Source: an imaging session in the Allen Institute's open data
# In a resting mouse, a missed change often sets inhibitory neurons of visual cortex pulsing at 4 Hz, and a drop of water quiets the rhythm

For most of an hour, a mouse at the first stage of learning a visual task let the stimulus go by. The inhibitory neurons of its primary visual cortex nevertheless registered which grating was on the screen, almost without error. When the mouse sat still through a change, the cells responded and then sank into a lull, and about two seconds after the change they often pulsed together four times a second. A handful of cells just under the brain's surface were driven hard during these bursts. One drop of water suppressed the rhythm and shifted activity from one set of inhibitory cells to another for about 20 seconds, long after the drinking had ended.

## The cells and the task

Cortical inhibitory neurons fall into several families. Parvalbumin cells inhibit the cell bodies of excitatory neurons, somatostatin cells inhibit their dendrites, and VIP cells mainly inhibit other inhibitory cells. Layer 1, at the surface, has its own set, including neurogliaform cells. Here all families carried the calcium indicator jGCaMP8s, so they were seen together but cannot be told apart.

The recording followed 764 cells in one adult female, in eight planes from 36 to 304 µm deep, each 400 µm across and imaged 10.7 times a second. That spans layer 1 and roughly all of layer 2/3. The neuropil, the mesh of inhibitory axons and dendrites between the cells, gave a pooled signal. Activity is given as percentage change in fluorescence (ΔF/F).

In this stage of the Allen Institute's change-detection task, a stationary grating stays on the screen and now and then turns by 90° (Garrett et al., 2020, eLife). A lick within a second earns water. There were four gratings, two of each orientation, and 357 changes, typically 8.6 s apart. The mouse earned water on 44 and missed 284. The other 29 came with a free drop, five at the start and 24 after runs of ten misses.

The mouse worked in spells. It answered 31% of changes that came within 30 s of a reward, and 3% of later ones, where chance licking would have scored about 6% and 1.5%. It ran for only 2% of the hour. All measurements below come from this one session.

## An ignored change brings a volley, a lull and then a rhythm

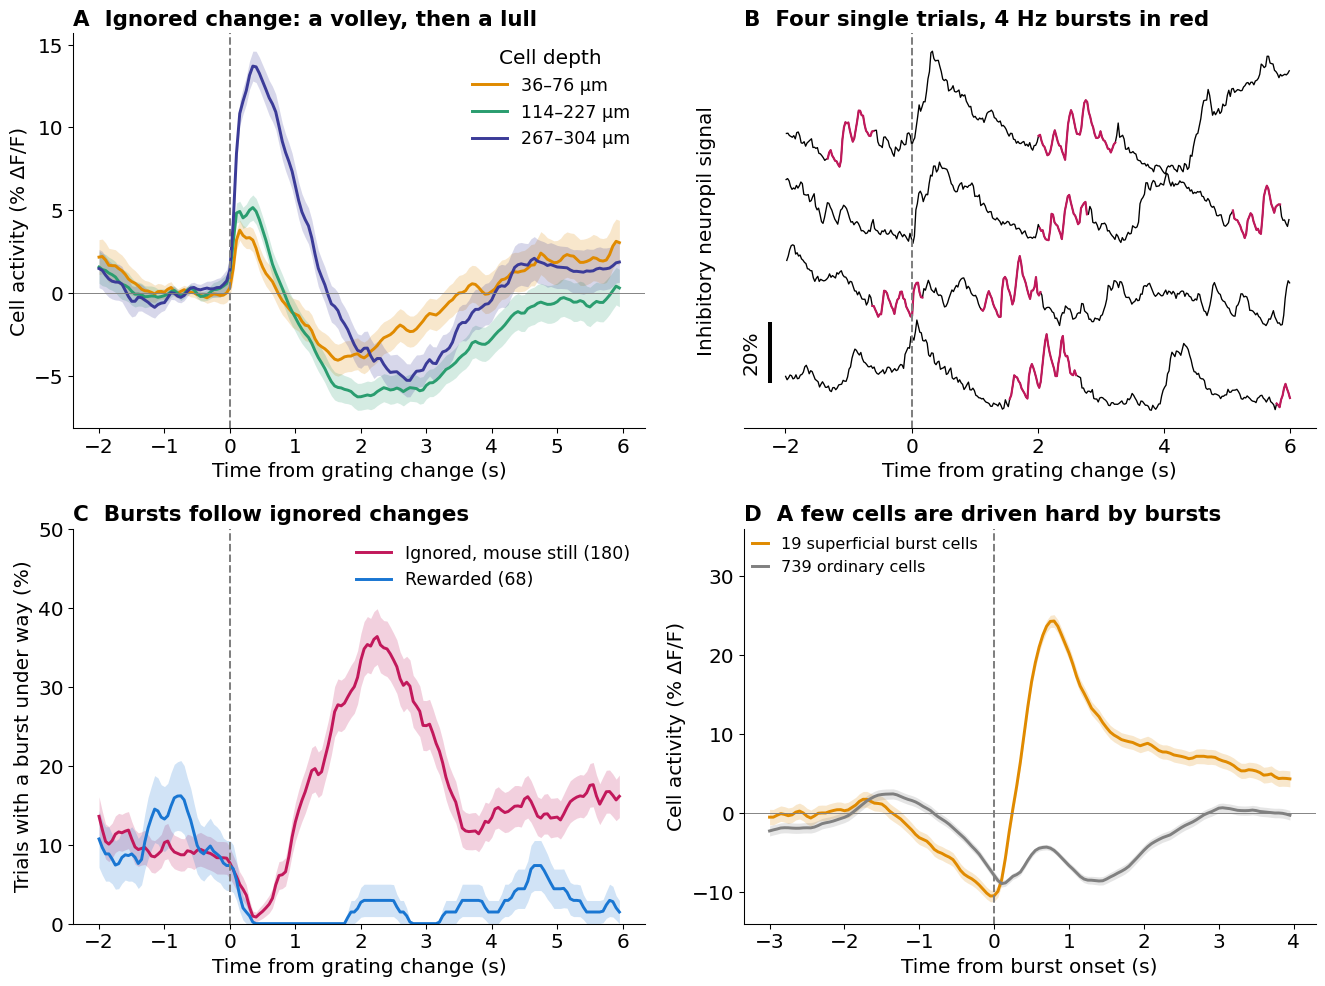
On 180 missed changes, called ignored here, the mouse neither licked nor moved the wheel appreciably. The inhibitory neuropil responded within a tenth of a second, and 48% of cells were excited, by a median of 9%. Among cell bodies the volley was strongest at depth (panel A). It recruited 73% of cells at 267–304 µm and 31% at 36–76 µm, as expected if excitation arrives from layer 4 below. The layer 1 neuropil nevertheless rose as much as the deepest, about 7%, and subtracting its glow makes the superficial count uncertain.

The lull involved more cells than the volley. Between 1.2 and 2.5 s after the change, 60% of cells were below their earlier level and only 11% above it. The network took about four seconds to recover.

Out of this lull came bursts of rhythmic activity (clear examples in panel B). The hour held 461 of them, at a median frequency of 4.0 Hz. A typical burst lasted 0.8 s, or three to four beats, and swung the neuropil signal by about 10%. All eight depths beat together to within about 15 ms. Bursts filled 15% of the time when the mouse was still and 0.3% when it moved.

Most bursts arose by themselves. An ignored change first interrupted the rhythm and then nearly doubled the chance of a new burst (panel C). One began 1–3 s after 58% of these changes, against 31% of equally quiet moments with no change. The median delay was 1.8 s. Lull and rhythm went together: the 46 quiet trials without a burst in the first 3.5 s showed no clear lull on average.

Only 2 of the 44 earned rewards, and none of the 24 later free drops, were followed by a burst at 1–3 s. But bursts were also rare (11%) after misses on which the mouse fidgeted or licked too late. The rhythm therefore seems to depend on staying at rest, more than on missing the change.

Breathing could shake the brain at a similar rate, but shaking should brighten some cells and dim others. Instead, 82% of cells followed the beat in step and fewer than 1% ran opposite to it.

Other work has described 3–5 Hz oscillations in mouse visual cortex that are evoked by visual stimuli and reduce responsiveness (Einstein et al., 2017, Journal of Neuroscience). They have been tied to the loop between cortex and thalamus and likened to the human alpha rhythm (Nestvogel and McCormick, 2022, Neuron). The bursts here are probably the same phenomenon. A plausible mechanism is that drive to the loop falls away after the volley, leaving thalamic cells to fire in rhythmic rebounds unless arousal keeps them depolarised.

The rhythm does not seem to cause the misses. Bursts occupied 9% of the time just before missed changes and 12% just before answered ones. The volley itself was somewhat weaker on misses, 10% against 15% in the deep cells over the first 0.2 s. Over half that gap disappeared when the quickest licks were left out, so early movement may account for it.

## A few cells near the surface specialise in the bursts

Most cells followed the beat while remaining at a low overall level. Twenty-five were clearly more active during bursts than during other still moments, in both halves of the session. No cell met that standard when burst times were shifted at random. Nineteen of the 25 lay in the top two planes, which held only 22% of all cells. Like other cells, these 19 dipped before a burst, but they then rose by a median of 29% within a second. Ordinary cells regained only about 4% before sinking again (panel D above).

The three most extreme cells all lay at 36 µm, in layer 1. They rose in 95–97% of bursts, by 55–64% on average. A change of grating moved them by 5% or less on average, and they were less active when the mouse moved. These cells sit in visual cortex, yet an internally generated rhythm drove them far better than the visual event did.

Their identity is unknown. Bugeon et al. (2022, Nature) found several inhibitory types that are most active when a resting mouse's cortex oscillates, including one subtype of putative neurogliaform cell and a putative layer 1 type of VIP cell. Both are candidates. As a guess, the burst cells receive thalamic axons that end in layer 1, and they inhibit the dendritic tufts of excitatory neurons while the rhythm lasts.

## One drop of water resets the network for 20 seconds

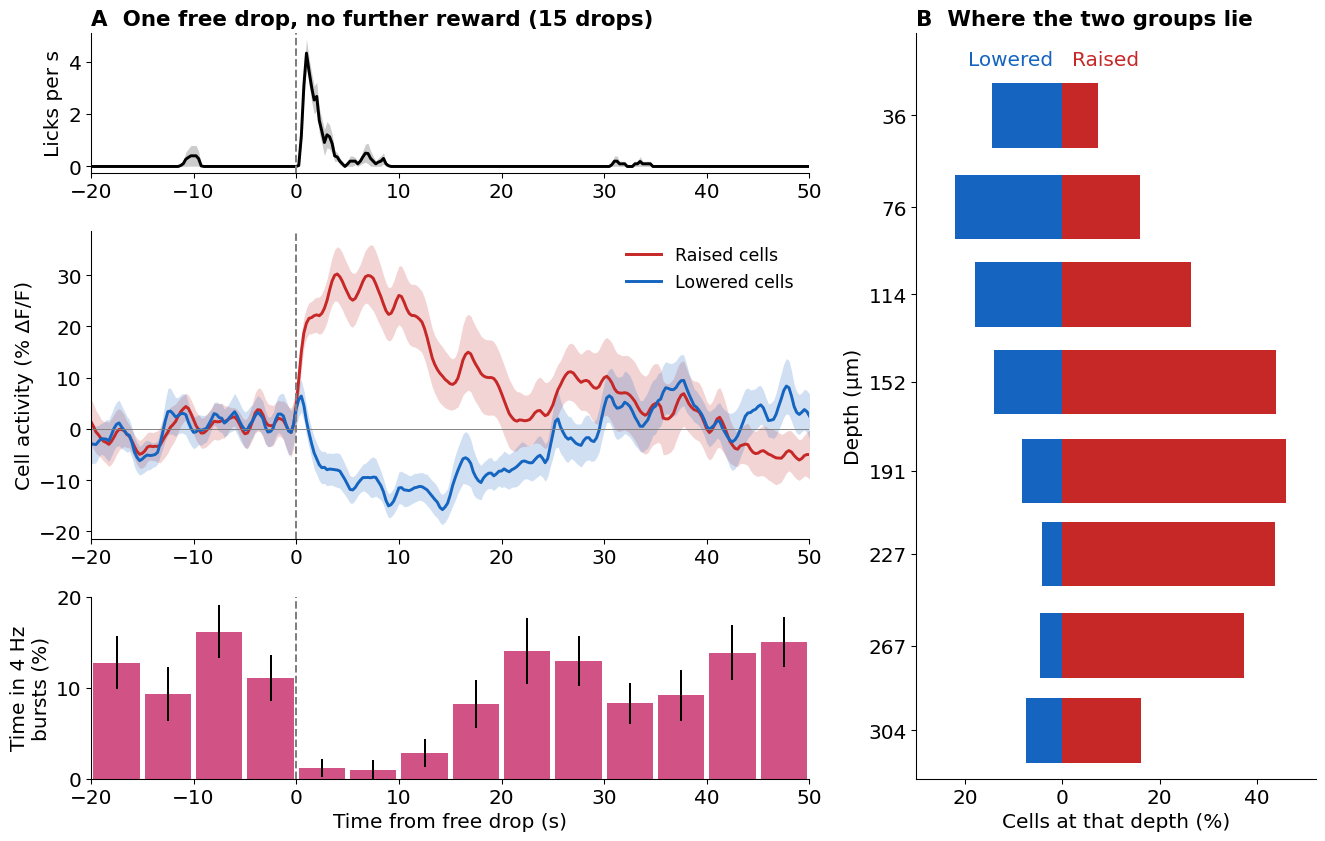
The 24 free drops given after runs of misses make a natural experiment, because the apparatus delivered them to a mouse that had stopped working. Each was 5 µl, and the first bout of licking was typically over in 2.2 s, although further licks followed about half the drops.

Between 5 and 20 s after the drop, 234 cells (31%) were still raised, by a median of 18%. Another 90 (12%) were lowered, by 12%. Randomly shifted drop times almost never yielded any such cells. The pattern across cells was much the same for the first twelve drops and the last twelve (correlation 0.86). Seven drops led to an earned reward within 20 s, but the shift was nearly as large without them. When no further reward followed, both groups returned close to baseline in 20–25 s (panel A).

The two groups lay at different depths (panel B). Raised cells made up 44% of the population at 152–227 µm but 12% in the top two planes. Lowered cells made up 19% of the top two planes and 6% of the bottom two. Seventeen of the 19 superficial burst cells fell after a drop. The rhythm fell with them, from 13% of the time beforehand to 1% in the first five seconds and 4% over the next fifteen.

Wheel movement does not explain the persistence. Counting only moments with no licking or wheel movement, the raised cells were still up by 14% and the lowered cells down by 13%. Seventeen unrewarded bouts of movement excited the raised cells just as strongly at first, but 5–20 s later they had left a rise of only 6%, against about 20% after water. The distinction was less clear for the lowered cells, which also dipped somewhat after unrewarded movement. They are not simply cells that arousal turns off, since 77% of them were above their average during the few seconds of fast running.

Reward is known to activate most VIP cells across the cortex (Szadai et al., 2022, eLife), and long-lasting pupil dilations come with sustained activity in cortical acetylcholine fibres (Reimer et al., 2016, Nature Communications). A slow neuromodulatory signal that excites some inhibitory cells, which in turn suppress others, would fit. Without pupil or face measurements, reward cannot be separated here from the arousal it causes.

The reset lasts about as long as the mouse's willingness to work, which suggests a link. But among changes within 30 s of a reward, neither group's prior activity predicted whether the mouse would respond. These cells marked recent reward better than they forecast the next decision.

## The cells keep reporting a grating that does not move

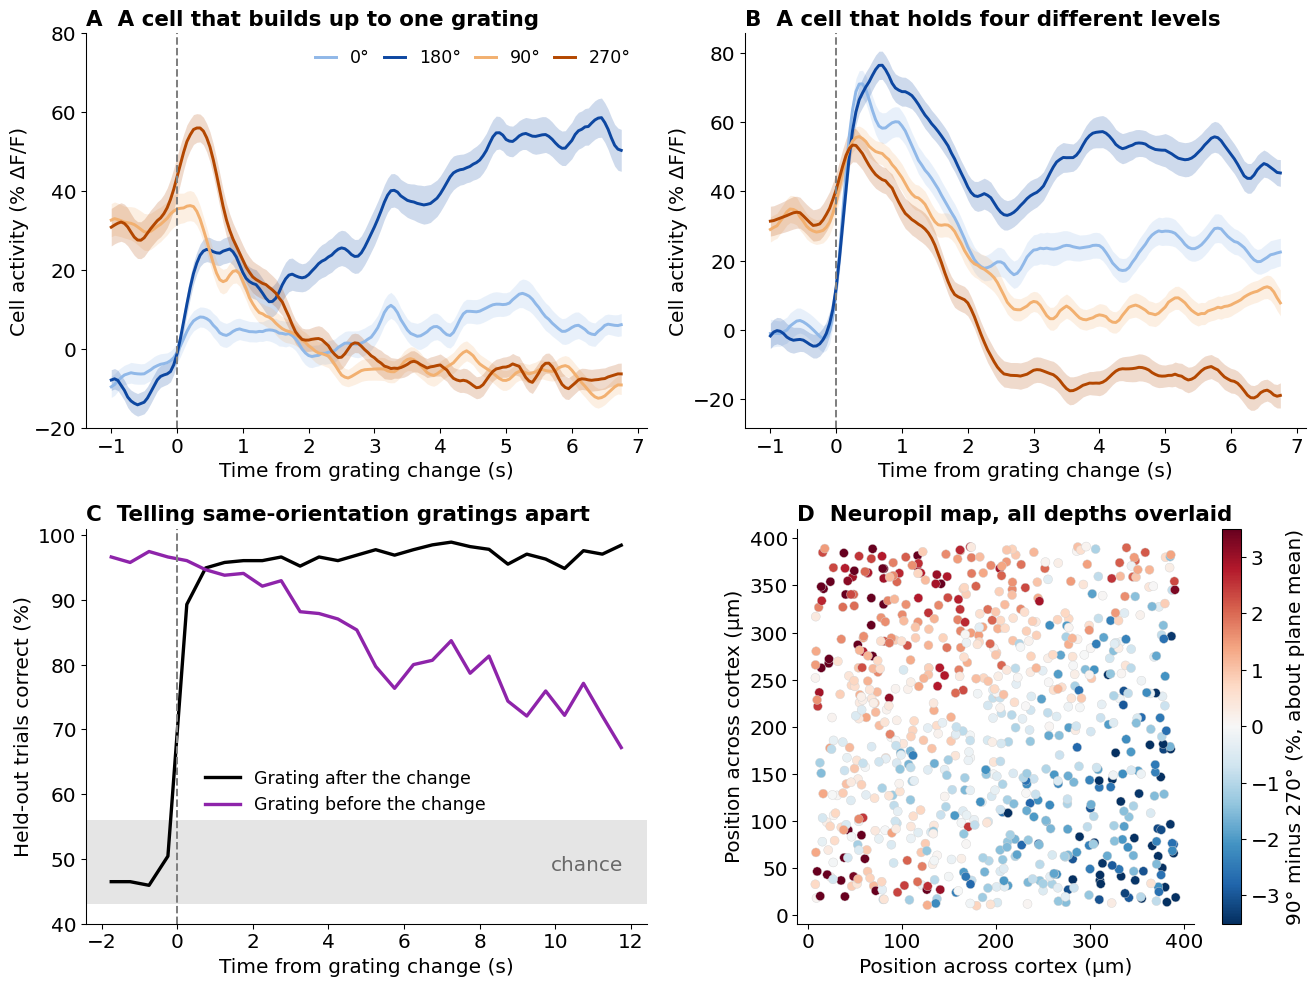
Responses to an unchanging image are usually expected to fade. Here, 3–6.5 s after a change, 82% of cells held different levels of activity for the four gratings. At 5–6 s the population identified the grating on 98% of held-out trials, equally on hits and misses. It was still right in 27 of the 28 cases in which a grating stayed on beyond 15 s.

Some cells acquired their preference slowly. One at 152 µm climbed for about five seconds under a single grating and settled low under the other three (panel A). One at 267 µm answered every change and then settled at four separate levels (panel B).

Inhibitory neurons in mouse visual cortex are mostly weakly tuned to orientation (Bugeon et al., 2022), and orientation was only part of what these cells signalled. Gratings labelled 0° and 180° share an orientation, as do 90° and 270°. Each pair presumably differs only in where the light and dark bars fall. Yet activity patterns differed as much within these pairs as between perpendicular gratings. The difference within pairs grew by more than half between one and nine seconds after the change. Slow build-up of calcium could contribute to that growth.

The preference formed a map (panel D). Neuropil on one side of the field favoured 90° and on the other side 270°. A smooth gradient accounted for 54% of the variation within planes, and about 30% for the other pair of gratings. Cell bodies followed the same direction, but the gradient explained only 6% of their differences, and 2% for the other pair.

The probable reason is that this patch of cortex views a small piece of the screen, comparable in size to the bars, which are 12.5° wide in the published task. A cell that pools its neighbours' activity loses their orientation preferences but keeps their shared position in visual space. It could therefore report whether a light or a dark bar covers that spot. Small eye movements may keep refreshing the signal.

## The previous grating leaves a trace

The cells also carried information about the grating that had gone (panel C above). Five to six seconds after a change, their activity revealed which of the two possible gratings had come before on 81% of held-out trials, or about 65% once the slow decay of calcium was discounted. Shuffled labels gave 43–56%. The fluorescence still gave about 72% at ten seconds, and even the grating two changes back could be read weakly, at 60–65%.

The upcoming grating could not be read (49%), which argues against slow drift. Licking, wheel movement and burst timing did not reveal the previous grating either.

The trace was about a quarter to a third the size of the signal for the current grating. It was not simply a faded copy of the earlier pattern, of which about 4% remained after the 90° and 270° gratings and, less certainly, 14% after the other pair. The likeliest explanation is a mixture of leftover calcium in some cells and adaptation, which has the opposite sign, in others or in their inputs. In line with adaptation, the neuropil map reversed weakly after the 90° and 270° gratings, like a negative afterimage. It did not do so for the other pair. Nothing here shows that the mouse uses this trace as a memory.

## The grating signal swells with spontaneous surges

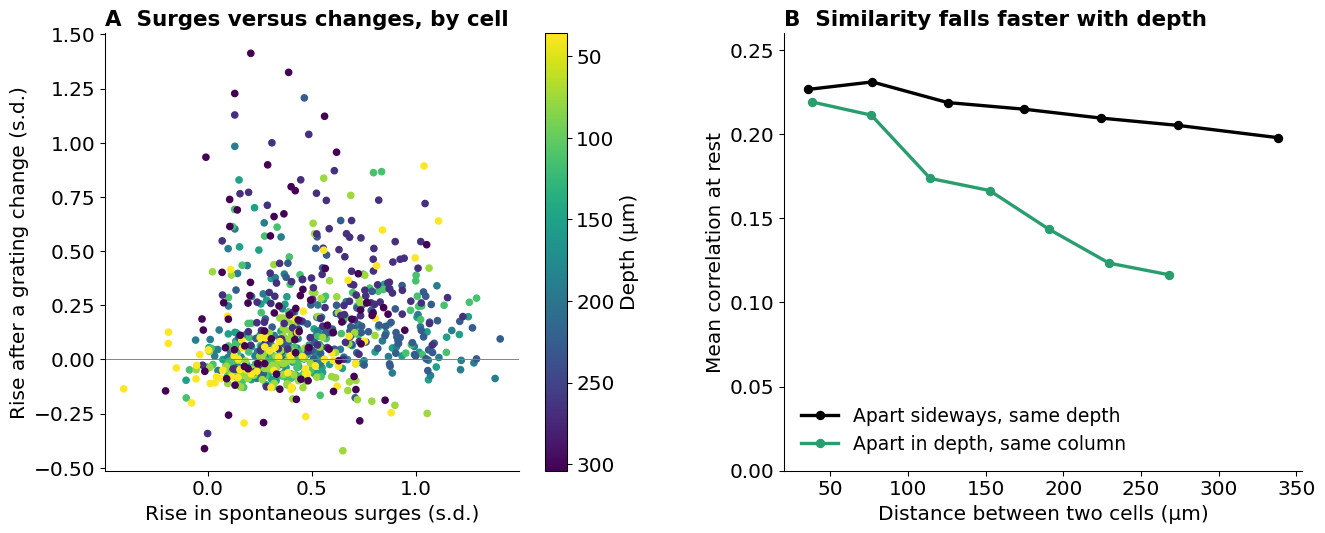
While mouse and grating were both still, the population surged about 15 times a minute, or 8 counting only the larger rises. Averaged over surges, 95% of cells rose. Surges rarely overlapped the 4 Hz bursts but often preceded them: a burst followed 40–50% of surges, against about 30% of quiet moments in general. A grating change may thus be an especially effective trigger for a sequence that the resting network also runs by itself.

Surges did not replay the response to a change. How strongly a cell joined the surges said little about how strongly it answered a change (correlation 0.16, panel A), although each measure was highly repeatable (0.98 and 0.94). Surges looked more like the activity at the start of a fidget (0.50), so they may be small fluctuations of arousal that never reach the wheel.

During a surge, the pattern specific to the grating on the screen was about 1.6 times as strong as in the trough just before, and 1.2 times its average strength. That is what a shared fluctuation in gain would produce, with each cell's steady visual input counting for more at the peak. A firing threshold, or a nonlinear indicator, could give the same result.

## Depth separates cells more than sideways distance does

With the mouse still and the average visual response set aside, cells within 50 µm of each other at one depth had a mean correlation of 0.23 (panel B above). At about 230 µm sideways it was still 0.21. At the same distance straight down it was 0.12.

About half of that gap arises because only the top and bottom planes lie so far apart, and their cells were less correlated even among themselves, at 0.17 for 230 µm sideways. Cells at 36 and 267 µm correlated at only 0.10 with each other, against 0.16 and 0.21 within their own planes. Cells at 304 µm, however, were as weakly tied to one another (0.12) as to cells at 76 µm. In the 37 s recorded before and after the task, presumably with no grating, the same pairs tended to be alike (0.38), although that sample is short.

Depth mattered in the other findings too. Among cell bodies, the visual volley was strongest in the deepest planes, the lasting rise after water in the middle ones, and the burst cells and water-suppressed cells were commonest near the top. The probable cause is that inhibitory families, and the long-range axons that reach them, are arranged in layers. Signals about the animal's state would then spread evenly across this patch of cortex while acting differently at each depth. Identifying these same cells by their gene expression would test that directly.

